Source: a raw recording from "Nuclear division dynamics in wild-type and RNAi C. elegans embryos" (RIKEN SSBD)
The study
A collection of 3D time-lapse recordings of early C. elegans embryos, either wild type (N2) or with one gene silenced by RNAi, made to measure nuclear division dynamics.

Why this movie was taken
It is one of at least two recordings of embryos after RNAi of rpb-2 (C26E6.4), which encodes a subunit of RNA polymerase II; wild-type recordings are available for comparison. Imaging is label-free DIC, so there are no fluorescent markers and grey levels show optical relief, not the amount of any molecule. The six panels are six focal planes of the same embryo, 3.5 µm apart, in reading order; a nucleus can pass from one panel to the next, and the panels are not six embryos. Scale 0.158 µm per pixel. Anterior is not marked. There are 178 frames, 40 s apart, from 0 to 118.0 min; time since fertilisation is not recorded. 105 frames are missing and black, so many events may fall in gaps. Each frame was shrunk and divided by its median brightness, so overall brightness changes cannot be interpreted. The recording was not selected for what it shows and may be uneventful.

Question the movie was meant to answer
When and where do nuclei divide in an early embryo after rpb-2 RNAi, and does this differ from wild type?

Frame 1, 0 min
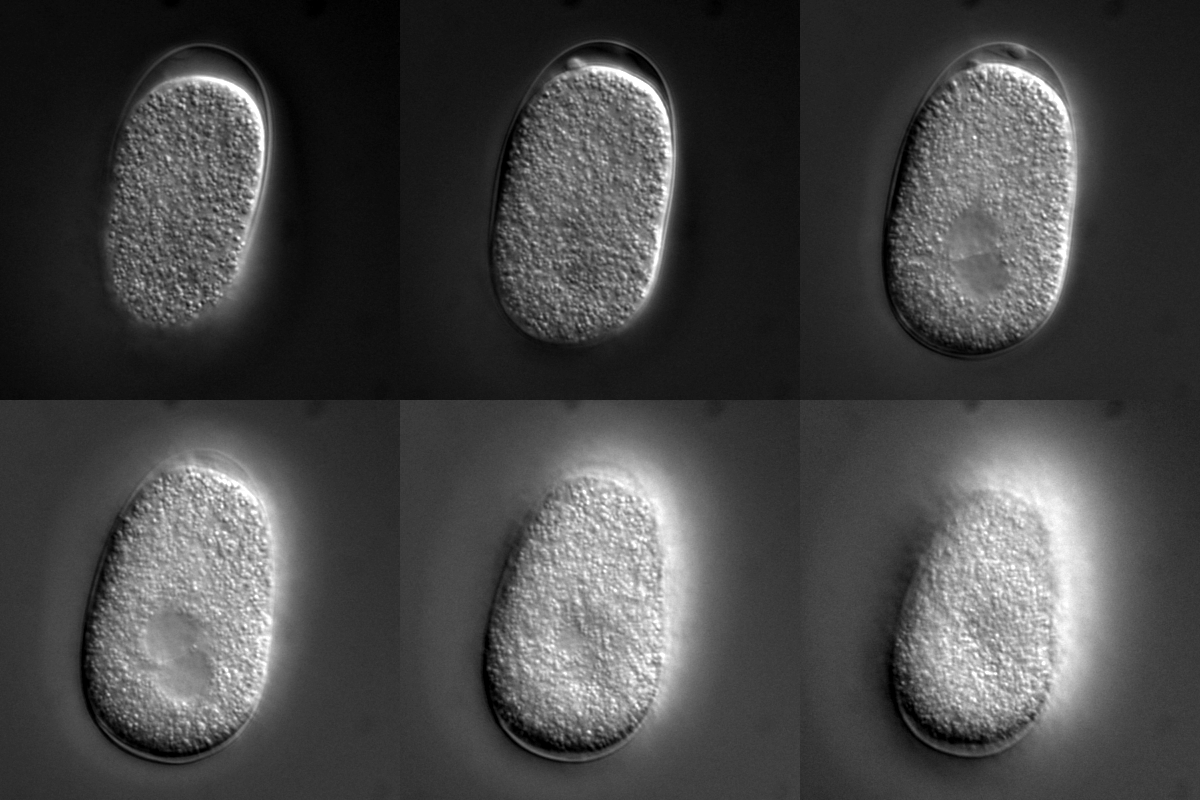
This is a one-cell *C. elegans* embryo with its two pronuclei, maternal and paternal, pressed together just before the first mitosis. They appear as two adjoining smooth discs in the middle planes, because yolk granules and other organelles are excluded from them. No furrow divides the granular cytoplasm, so this is still the zygote.

The pair lies off-centre. In wild type, the oocyte pronucleus travels on dynein and sperm-derived microtubules to meet the sperm pronucleus in the posterior half. The small body under the eggshell at the opposite end is probably a polar body, which usually marks the anterior. Both clues suggest that the pronuclei lie toward the posterior, though polarity is not yet proven.

Normally the pronuclei and their centrosomes next move to the centre and rotate, and the spindle is then pulled posteriorly, giving a larger AB and a smaller P1. PAR polarity later makes AB divide before P1.

RPB-2 is a core subunit of RNA polymerase II. Early cleavages run largely on maternal RNA and protein, so its depletion should spare them and affect later divisions, as zygotic transcription becomes necessary. Oocyte supplies could also have been reduced, but this normal-looking meeting gives no sign of it.

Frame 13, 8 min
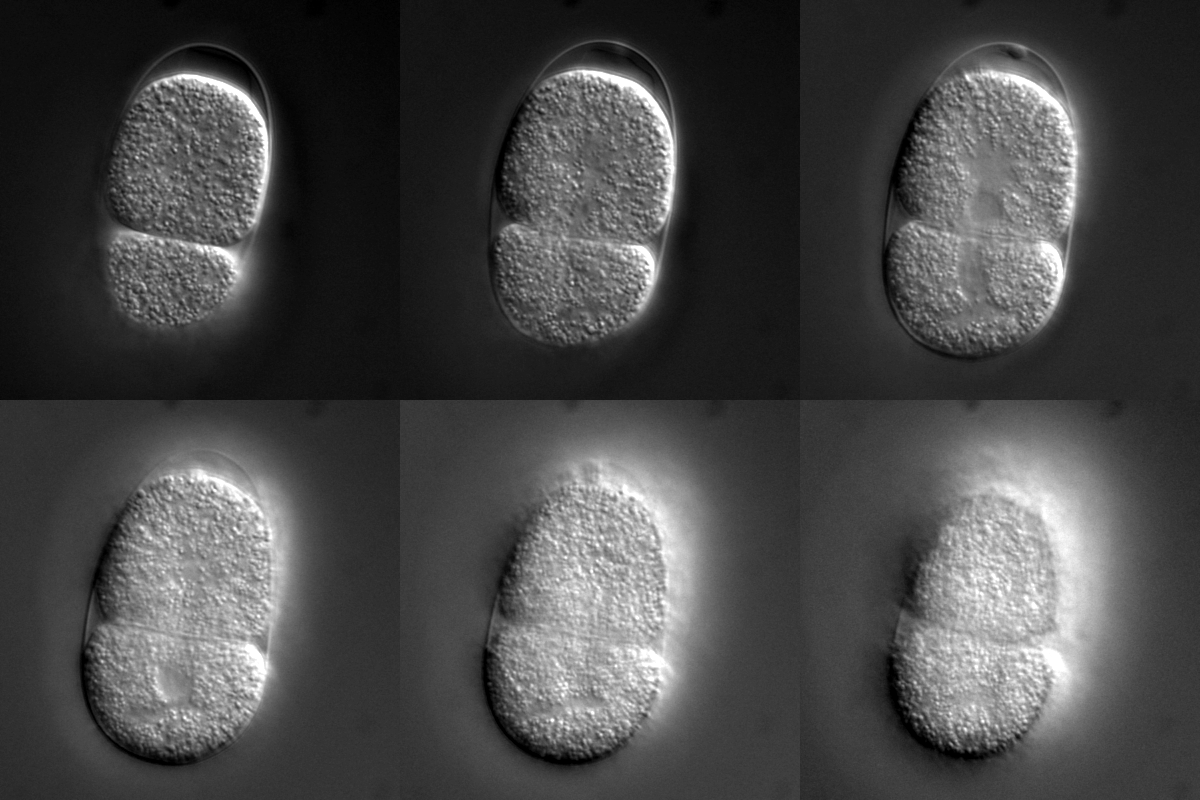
The zygote has completed its first mitosis and split unequally, so PAR polarity and the spindle-pulling machinery evidently worked. By 1 min the joined pronuclei had moved toward the centre and turned about a quarter-turn, so their shared boundary ran along the long axis. Centrosomes normally sit at the ends of that boundary, so this turn, probably driven by dynein pulling on astral microtubules, would align the spindle lengthwise.

By 4 min the pronuclear outlines had faded as the envelopes broke down. At 5 min a long granule-poor spindle zone and a dent in one flank mark probable anaphase and the start of actomyosin furrowing. By 8 min a boundary separates a larger cell, on the polar-body side, from a smaller one. These are AB and P1, supporting the earlier guess at anterior. Small smooth nuclei are re-forming in both, among clear areas left by the spindle and asters.

Nothing here suggests that *rpb-2* RNAi impaired this division, as expected if maternal stores drive it.

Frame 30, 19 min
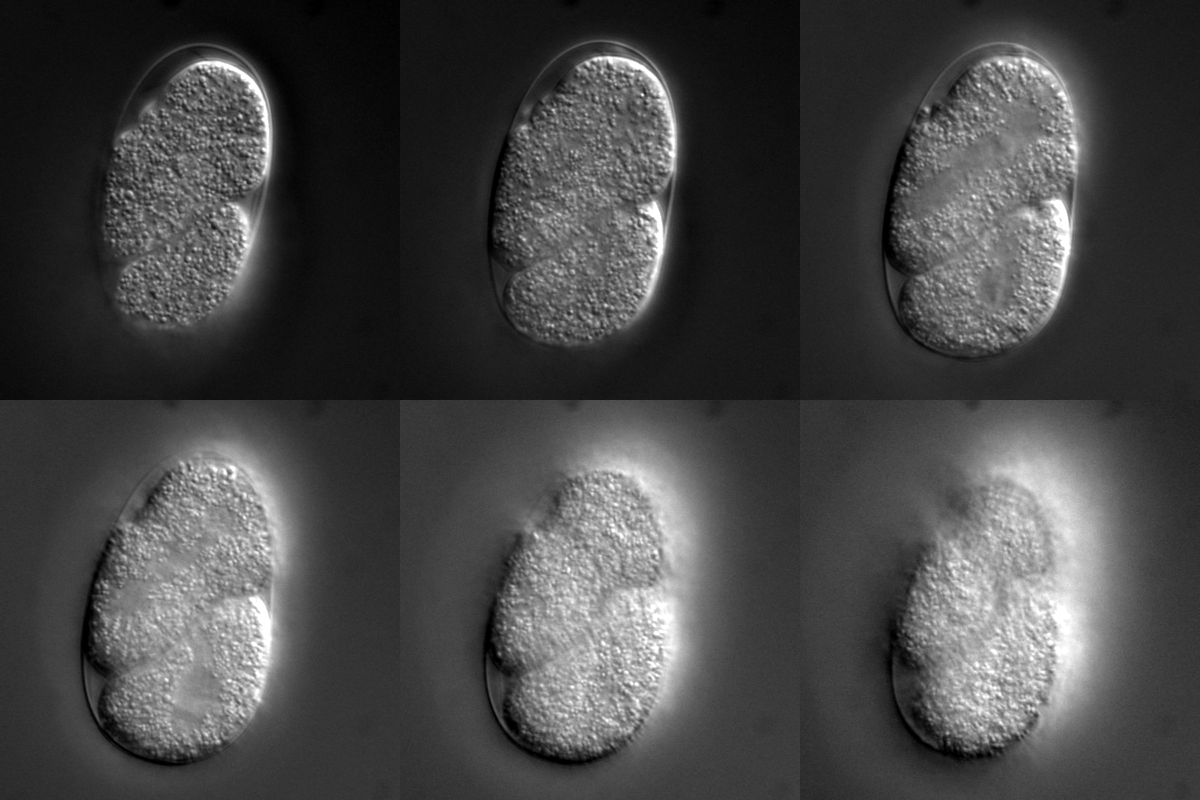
AB has entered mitosis ahead of P1 and is now in anaphase, so the two sisters keep the asynchrony that PAR polarity normally sets, partly by giving AB more of the cell-cycle activators. Both nuclei swelled into smooth discs by 12-15 min. By 15 min AB bulged into P1, probably as its cortex stiffened for mitosis. At 17 min AB's nuclear outline had turned ragged while P1's was still round, so AB's envelope broke down first.

By 19 min a long granule-poor spindle zone crosses AB, and a dent in its anterior flank marks probable furrowing. The AB spindle normally forms crosswise; here AB has elongated obliquely and tilted its border with P1, as expected when a lengthening spindle is confined by the eggshell. P1's round nucleus has given way to a clear zone lying roughly lengthwise, probably its assembling spindle.

The order and geometry look wild-type, so *rpb-2* RNAi shows no clear effect yet.

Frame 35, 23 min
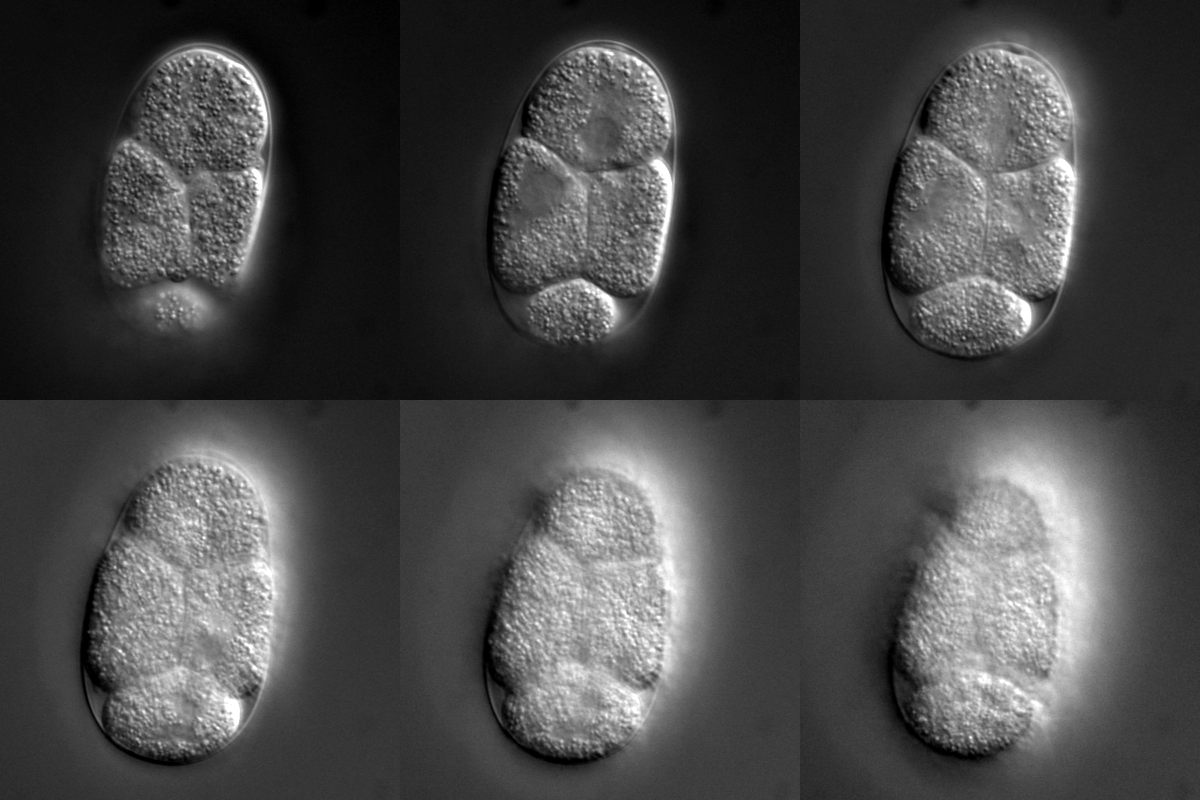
The embryo has reached the four-cell stage, with AB completing its furrow before P1 and its body axes now readable. By 20 min a boundary separated AB's daughters, ABa at the anterior and ABp displaced along one flank, while P1 was still undivided. By 23 min P1 had split unequally into EMS, opposite ABp, and a smaller P2 at the posterior pole; its furrowing fell in the gap. ABp and EMS share a straight wall whose posterior end abuts P2, giving the wild-type diamond with ABp dorsal and EMS ventral.

Smooth nuclei have re-formed in ABa and ABp, whereas EMS and P2 show only vaguer clear zones, consistent with their later mitotic exit.

In wild type, P2's contacts let it signal by Delta–Notch to ABp and by Wnt to EMS. Zygotic transcription also starts around now in somatic cells, while PIE-1 represses it in P2. Loss of RPB-2 could therefore begin to matter, but no defect is visible yet.

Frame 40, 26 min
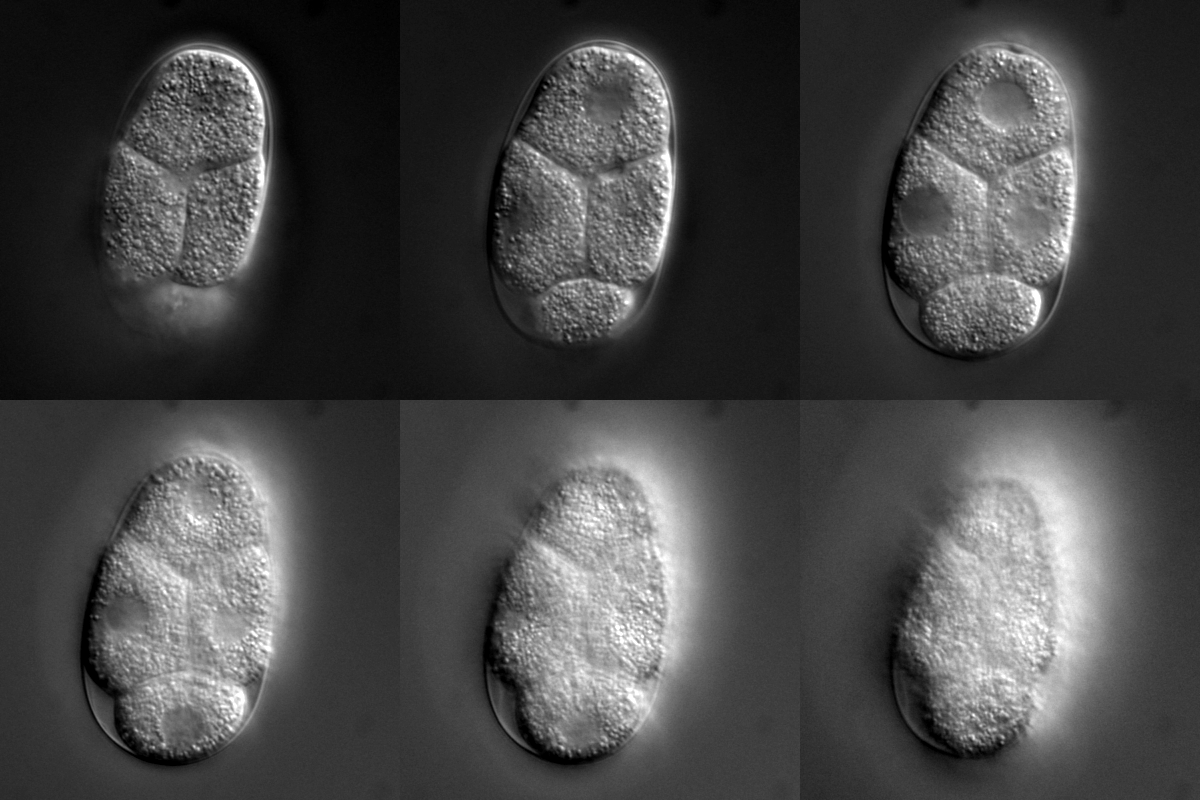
All four cells are now in interphase, rebuilding and enlarging their nuclei between divisions. ABa, ABp and EMS each hold a smooth nucleus in the middle planes, and P2's lies in deeper planes, so the clear zones in EMS and P2 have resolved into nuclei. Import through the nuclear pores probably drives the swelling. ABa's nucleus is the largest and sharpest, in keeping with the earlier mitotic exit of the AB daughters. Both AB nuclei have also shifted from near the shared border toward their cell centres, probably as microtubules pull on their centrosomes.

The cells have flattened against one another. ABa's rounded posterior face has become a wedge fitting between ABp and EMS, and the cleft at the ABa–ABp flank has closed. Relaxing cortical tension after mitosis, helped by adhesion, would explain this.

P2 has also finished forming a nucleus, so *rpb-2* RNAi has not visibly blocked mitotic exit or nuclear assembly in any lineage.

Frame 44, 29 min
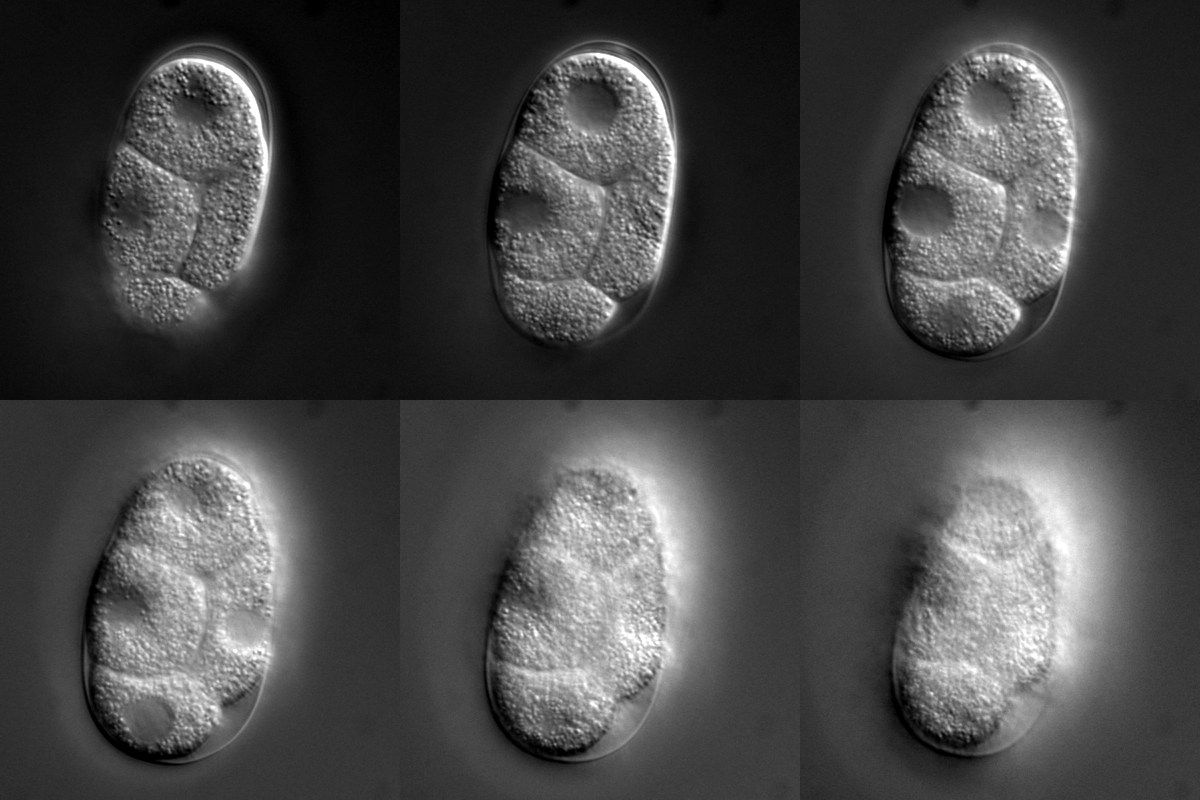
The four cells have slid past one another inside the eggshell without dividing, and P2 has moved most. At 27 min P2 still sat at the posterior pole with a fluid gap on its ABp side; by 29 min it has tucked under ABp, closing that gap and opening one on the EMS side. The ABp-P2 contact now looks broader in the middle planes, which would favour Delta–Notch signalling, while the EMS-P2 contact has shrunk.

ABp bows its once-straight wall into EMS, so ABp's cortex may be stiffening before mitosis, as AB's did earlier. Differences in adhesion probably help, since wild-type studies report weak cadherin-based attraction between EMS and P2. The AB nuclei have also shifted to shallower planes, so some rolling of the whole cell group could contribute.

All four nuclei remain intact, those of ABa and ABp largest and sharpest, in keeping with AB daughters preparing to divide first. No effect of *rpb-2* RNAi is evident.

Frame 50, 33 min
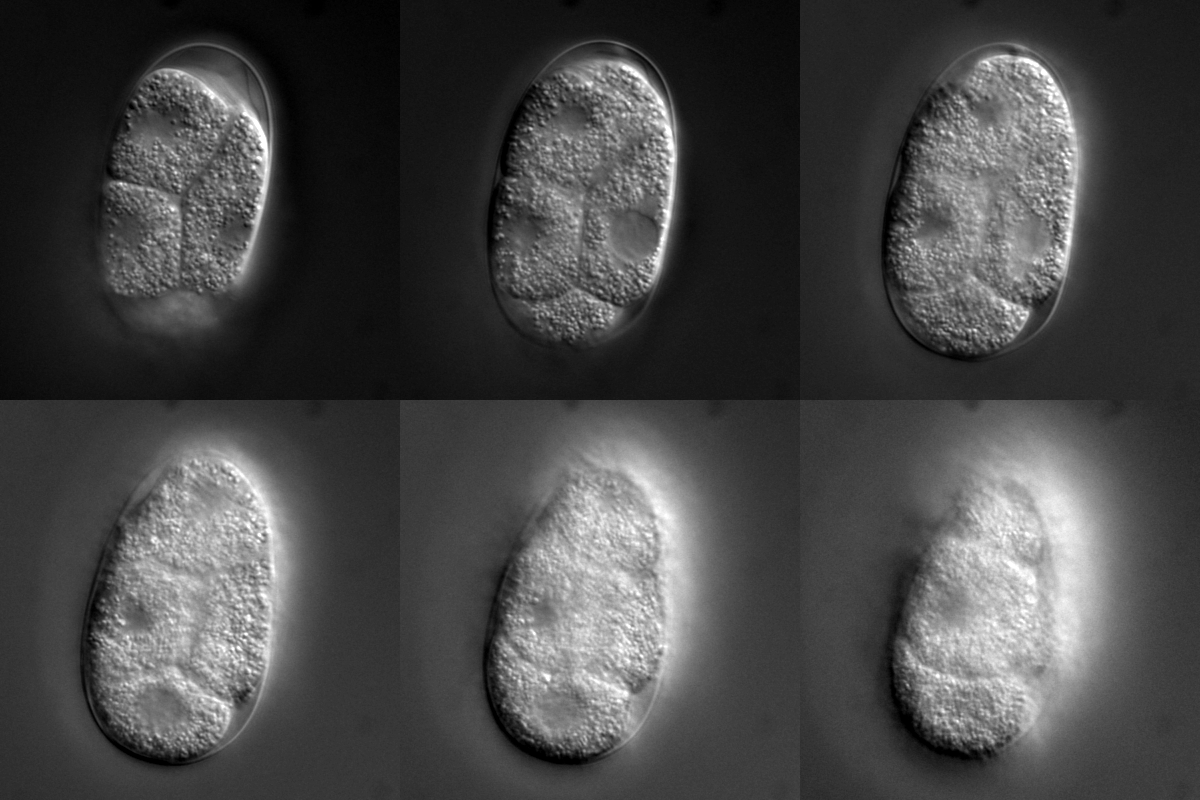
ABa and ABp have entered mitosis together ahead of EMS and P2. By 31 min their nuclei had become smaller and ragged, indicating envelope breakdown, and by 33 min only diffuse granule-poor zones remain. ABa's clear zone shifts from its dorsal side in shallow planes toward its ventral side in deeper ones, while ABp's also runs through several planes. Both spindles therefore probably lie largely through the depth, across the left-right axis, in or near anaphase. No completed boundary between daughters is resolved.

EMS and P2 still have round nuclei, and EMS's has swollen, preserving the wild-type division order. EMS has extended anteriorly in shallow planes and its nucleus has risen toward them, probably as ABa's tilted spindle and cortical forces displace it. In wild type, a similar spindle skew establishes left-right asymmetry.

ABp's wall with EMS has straightened and P2 again meets both cells, so the reduced EMS–P2 contact was temporary. The AB lineage shows no obvious *rpb-2* RNAi block to mitotic entry.

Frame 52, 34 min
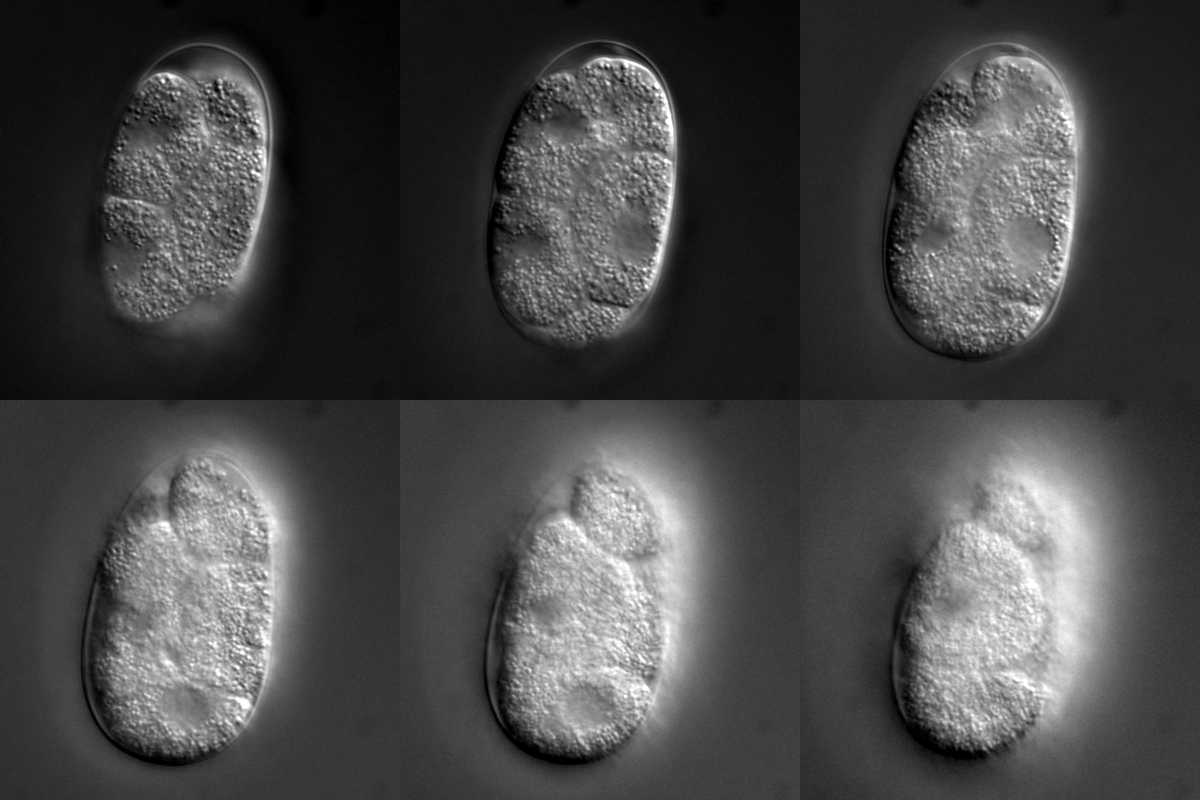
ABa is cleaving and ABp is elongating as their depth-oriented spindles tilt, carrying daughter territories in opposite directions. Within about 40 s a cleft cut into ABa's anterior surface; it has since deepened between a shallow dorsal lobe and a deeper ventral, more anterior one. Both hold granule-poor zones, probably separated chromosome masses and spindle poles. ABp's shallow part has spread posteriorly while its deepest part has pushed anteriorly, although no complete wall between its daughters is resolved.

Wild-type ABa and ABp skew together through chiral actomyosin cortical flow, which places the left daughters anteriorly. If the planes run from the embryo's right to its left, the anterior-shifted deep lobes are the future ABal and ABpl, a normal handedness.

EMS has withdrawn from its shallow anterior position and P2 has shifted ventrally, probably pushed by the AB cells. Both keep round nuclei, so they still lag in the cycle. *rpb-2* RNAi has not visibly impaired AB spindle skew or ABa furrowing.

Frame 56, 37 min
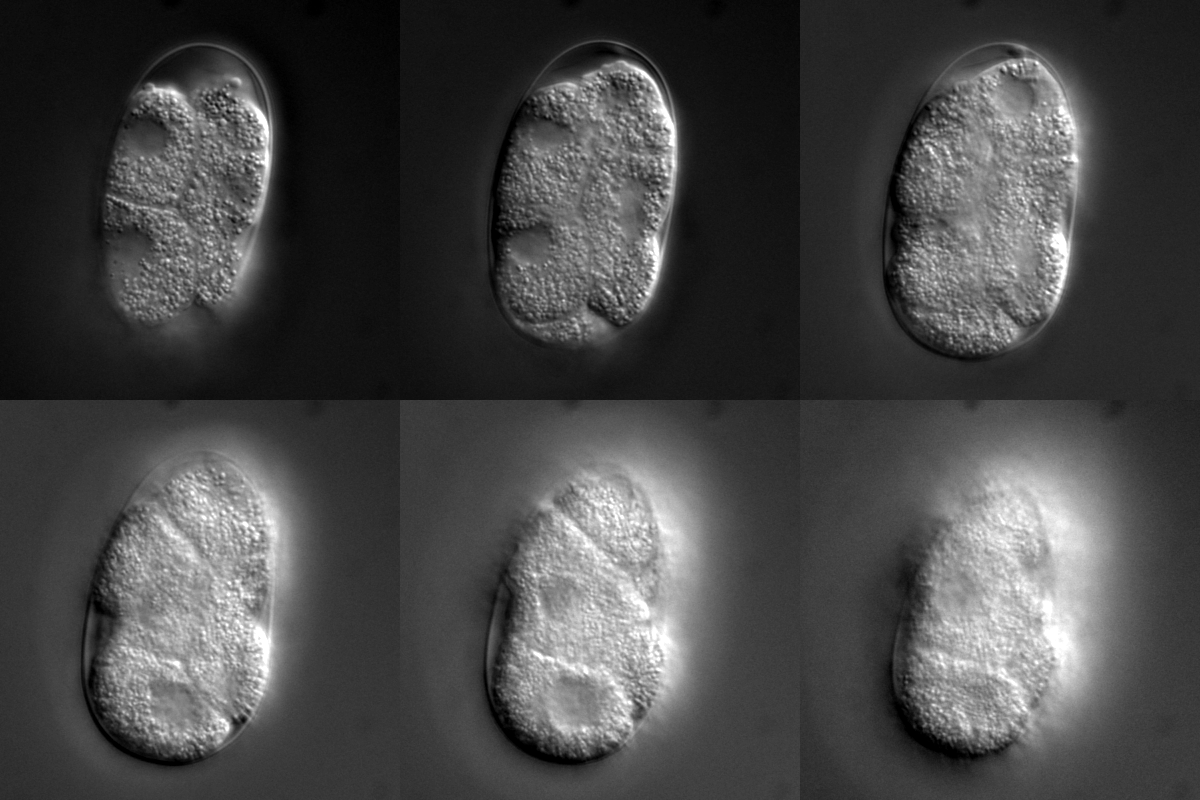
ABa and ABp have finished mitosis, and EMS has now entered it, so the wild-type order AB daughters, then EMS, then P2 is holding. Four small smooth nuclei have re-formed: two in the shallow dorsal cells, ABar and ABpr, one at the anterior tip in a middle plane, ABal, and one deep, ABpl (names assume the earlier handedness). ABp's complete furrow is not seen, but its well-separated nuclei and a dorsal notch support division. ABal's deep lobe has flattened against ABpl along a straight oblique wall, probably as cortical tension relaxes and adhesion spreads the contact.

EMS's round nucleus gave way by 35 min to an elongated clear zone along the embryo's long axis, the orientation that P2's Wnt and Src signals promote in wild type. A ventral notch by 37 min may be EMS's furrow, though no MS–E boundary is visible.

P2 retains a large round nucleus. *rpb-2* RNAi has not visibly blocked these maternally supplied cycles.

